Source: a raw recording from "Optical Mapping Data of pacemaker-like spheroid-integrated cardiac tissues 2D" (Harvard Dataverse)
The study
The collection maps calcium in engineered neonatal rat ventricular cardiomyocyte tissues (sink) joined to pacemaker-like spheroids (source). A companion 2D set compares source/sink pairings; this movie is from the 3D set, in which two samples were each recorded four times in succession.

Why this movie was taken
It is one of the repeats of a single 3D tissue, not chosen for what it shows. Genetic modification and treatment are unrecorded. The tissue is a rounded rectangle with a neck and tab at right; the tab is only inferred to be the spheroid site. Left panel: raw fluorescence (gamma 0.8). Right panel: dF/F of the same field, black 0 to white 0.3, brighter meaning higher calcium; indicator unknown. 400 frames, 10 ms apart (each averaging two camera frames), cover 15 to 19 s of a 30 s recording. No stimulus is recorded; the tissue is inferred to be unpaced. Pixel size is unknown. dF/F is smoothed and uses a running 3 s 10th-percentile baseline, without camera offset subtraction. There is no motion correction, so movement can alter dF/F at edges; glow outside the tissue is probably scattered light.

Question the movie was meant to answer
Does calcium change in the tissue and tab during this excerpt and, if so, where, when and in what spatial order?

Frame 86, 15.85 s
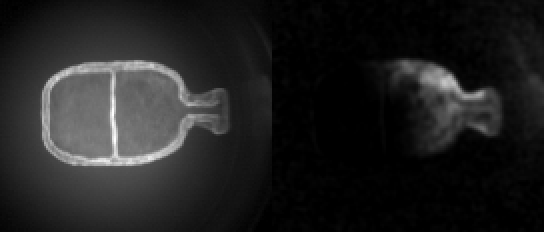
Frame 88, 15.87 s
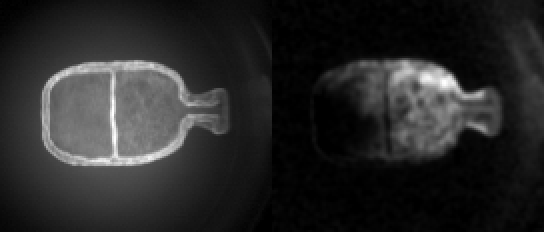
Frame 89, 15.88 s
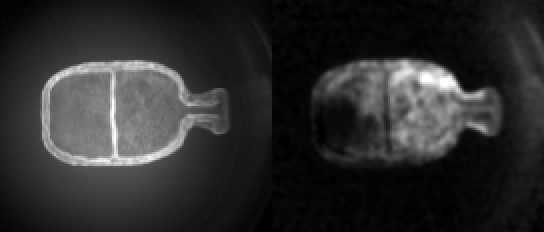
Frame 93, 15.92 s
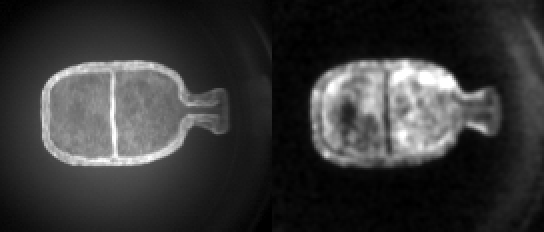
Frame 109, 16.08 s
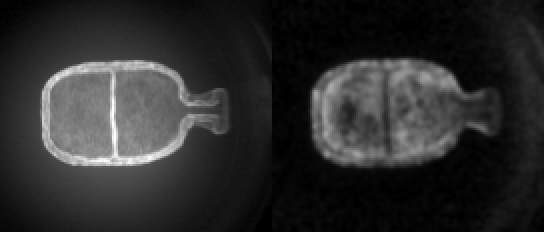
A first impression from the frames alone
The tab has two stages: a slow faint calcium creep at the outer wall, then a steep upstroke that starts in the upper tab. In the frames, all four tab onsets begin as a faint outer-wall signal while the neck and body are at baseline (about 15.68, 16.74, 17.82 and 18.92 s). The signal creeps for roughly 0.15 s before the shoulder fires. The steep upstroke then begins in the upper tab and runs both into the neck and back into the lower tab, so the earliest site and the site of rapid takeoff are not the same. A uniform propagated action potential across so small a structure would be expected to take far less time. Established work describes diastolic calcium release before the action potential in sinoatrial cells and slow conduction in TBX18 spheroids. By inference, the outer wall could hold the leading cells and the upper tab the exit site, with electrotonic loading by the sink stretching the approach to threshold. Temporal and spatial smoothing could lengthen the foot of the signal, and voltage is not recorded.

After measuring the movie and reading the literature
Faint calcium ramp precedes each engineered tissue beat
Before each of 15 measured beats of one lab-grown heart tissue, calcium at the far wall of its small tab rose slowly for about a tenth of a second, and only then did a neighbouring part of the tab fire, sending the beat both into the tissue and back into that wall.

What is missing comes first: voltage, cell identity, drugs, uncoupling and a wild-type tab would be needed to say why this happens, and none was available. All 15 complete beats come from one tissue.

The tissue beats about once a second, each beat starting in the small tab at its right-hand end. The early glow the first reader saw at the tab's outer wall is real. In raw images, the wall climbs at about 22 %/s for roughly 140 ms and reaches 3%, while the lower neck and body stay at or below baseline and the upper neck joins only near the end. It precedes 15 of 15 beats; a region chosen from the main movie alone shows it in 12 of 12 held-out beats. The lower tab has a weaker early rise in 11 of 15.

The second half of the claim also holds. The upper tab starts about 50 ms after the wall but reaches half-maximum first (-31 ms relative to the shoulder). The wave goes out along the upper neck (-20 ms) and back into the outer wall (-12 ms) and lower tab (+6 ms). Upper tab, wall, lower tab was the order in 15 of 15. The first site to stir is not the first to take off. One correction: the upper tab is itself slow, and the rise sharpens toward the body.

Processing did not make it. The raw panel has no temporal filtering, other baselines give the same size, and movement could add about 0.2% of the 3%. Blur from neighbours does not fit. The excerpt limits the sample but not the pattern, and single beats show it. Each pixel does pool many cells at different depths.

That pooling leaves the cause open. A diastolic calcium ramp in many wall cells, as in sinoatrial cells (abstracts), and a few poorly coupled cells firing early fit about equally: the ramp slows in 10 of 15 beats and speeds up in 5. A two-component fit was no help, since it improved every region. Longer intervals tended to have longer, higher ramps (n = 11), which is exploratory. Ordinary neonatal automaticity in a loaded tab remains possible.

The record does not mention this. The nearest paper opened, on TBX18 spheroids, shows slow propagation in the source; sinoatrial work describes local releases before neighbouring transients. What is left as new is the tissue-scale ramp with a separate takeoff site in an engineered tissue. The deciding test is cell-resolved calcium with voltage at the outer wall, beside a wild-type tab.

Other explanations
1. Temporal filter. Raw noise lag-1 autocorrelation is 0.01 to 0.02, and the ramp spans about 14 frames. Excluded at 10 ms resolution.
2. Movement. A 3% change at the wall would need about 0.5 px of shift; the estimated shift at -50 ms (about 0.03 px) gives about 0.2%. It could distort the size slightly, not create the ramp. About 0.03.
3. Scattered or blurred light. Against: wall rises while upper tab is at zero and body is falling; background above and below is flat at -50 ms; a mixture of neighbours leaves up to 1.3% unexplained at -110 ms. For a small part: background to the right is +0.5% at -50 ms, and glow dilutes tab amplitudes. About 0.02.
4. Running-percentile baseline. The ramp is in the raw panel and keeps its size with three other baseline windows (2.8 to 2.9%). Excluded.
5. Averaging beats. Single beats show it in 15/15. Excluded for the ramp; averaging cells within the wall is not excluded.
6. A minority or deep layer of wall cells firing fully and early, then delayed conduction. For: mean early component near 2 to 3%; averaged wall pixels at most 28% of their own peak at -60 ms, so no region is fully active. Per-pixel noise is 1.5% per frame and each pixel pools cells, so cell steps cannot be resolved. About 0.35.
7. Ordinary spontaneous beating of neonatal myocytes in a loaded tab, nothing special about a spheroid. No control was offered; not excluded, and it overlaps with the best explanation.

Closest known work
NEAREST OPENED: PMC6864514 (passages). Same: pacemaker spheroids driving neonatal rat ventricular tissue, calcium mapping, source-sink mismatch, slower propagation inside TBX18 spheroids (6.5 vs 10.9 cm/s). Differs: 2D; passages read give beat origin, rate and velocity, not a pre-upstroke ramp or a takeoff site apart from the first active site. Its figures and videos were not seen.
PMC9780451 (passages opened): states that in intact sinoatrial tissue some cells give only local calcium releases preceding transients in adjacent cells; models this. Same pattern; differs in being native node at cell resolution, with modelled voltage.
PMC6698704 (passages opened): maps mouse sinoatrial leading site by upstroke midpoint; no early ramp in the passages read.
PMC9408910 (opened): TBX18-transduced neonatal rat cells; the passage found was on HCN genes, not calcium timing.
PMC5612473, PMC3695077, PMC6121616 (abstracts only): late-diastolic local releases in single sinoatrial cells.
PMC4244803 (abstract only): sinoatrial source-sink architecture.
PMC9665107 (could not be opened): known by title and citation.
LEFT AS NEW: the tissue-scale ramp and separate takeoff site in an engineered 3D tissue.

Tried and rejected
Filter foot, running baseline, movement, scattered light and beat averaging were each tested and rejected as the source of the ramp. Region chosen after seeing the maps: checked with a main-only region on held-out beats, 12/12. Duplicate frames: none in four movies; tab values reach at most about 116 of 255, not saturated. Two-component fit rejected as proof, as it improved every region fitted. A saturating ramp rejected as a firm claim: 10/15 slow, 5/15 speed up. A fixed 0.8% threshold gave a lead of -145 ± 20 ms, close to the 4%-of-peak value. Conduction speed in real units not attempted: pixel size unknown. Last search refused, allowance used.

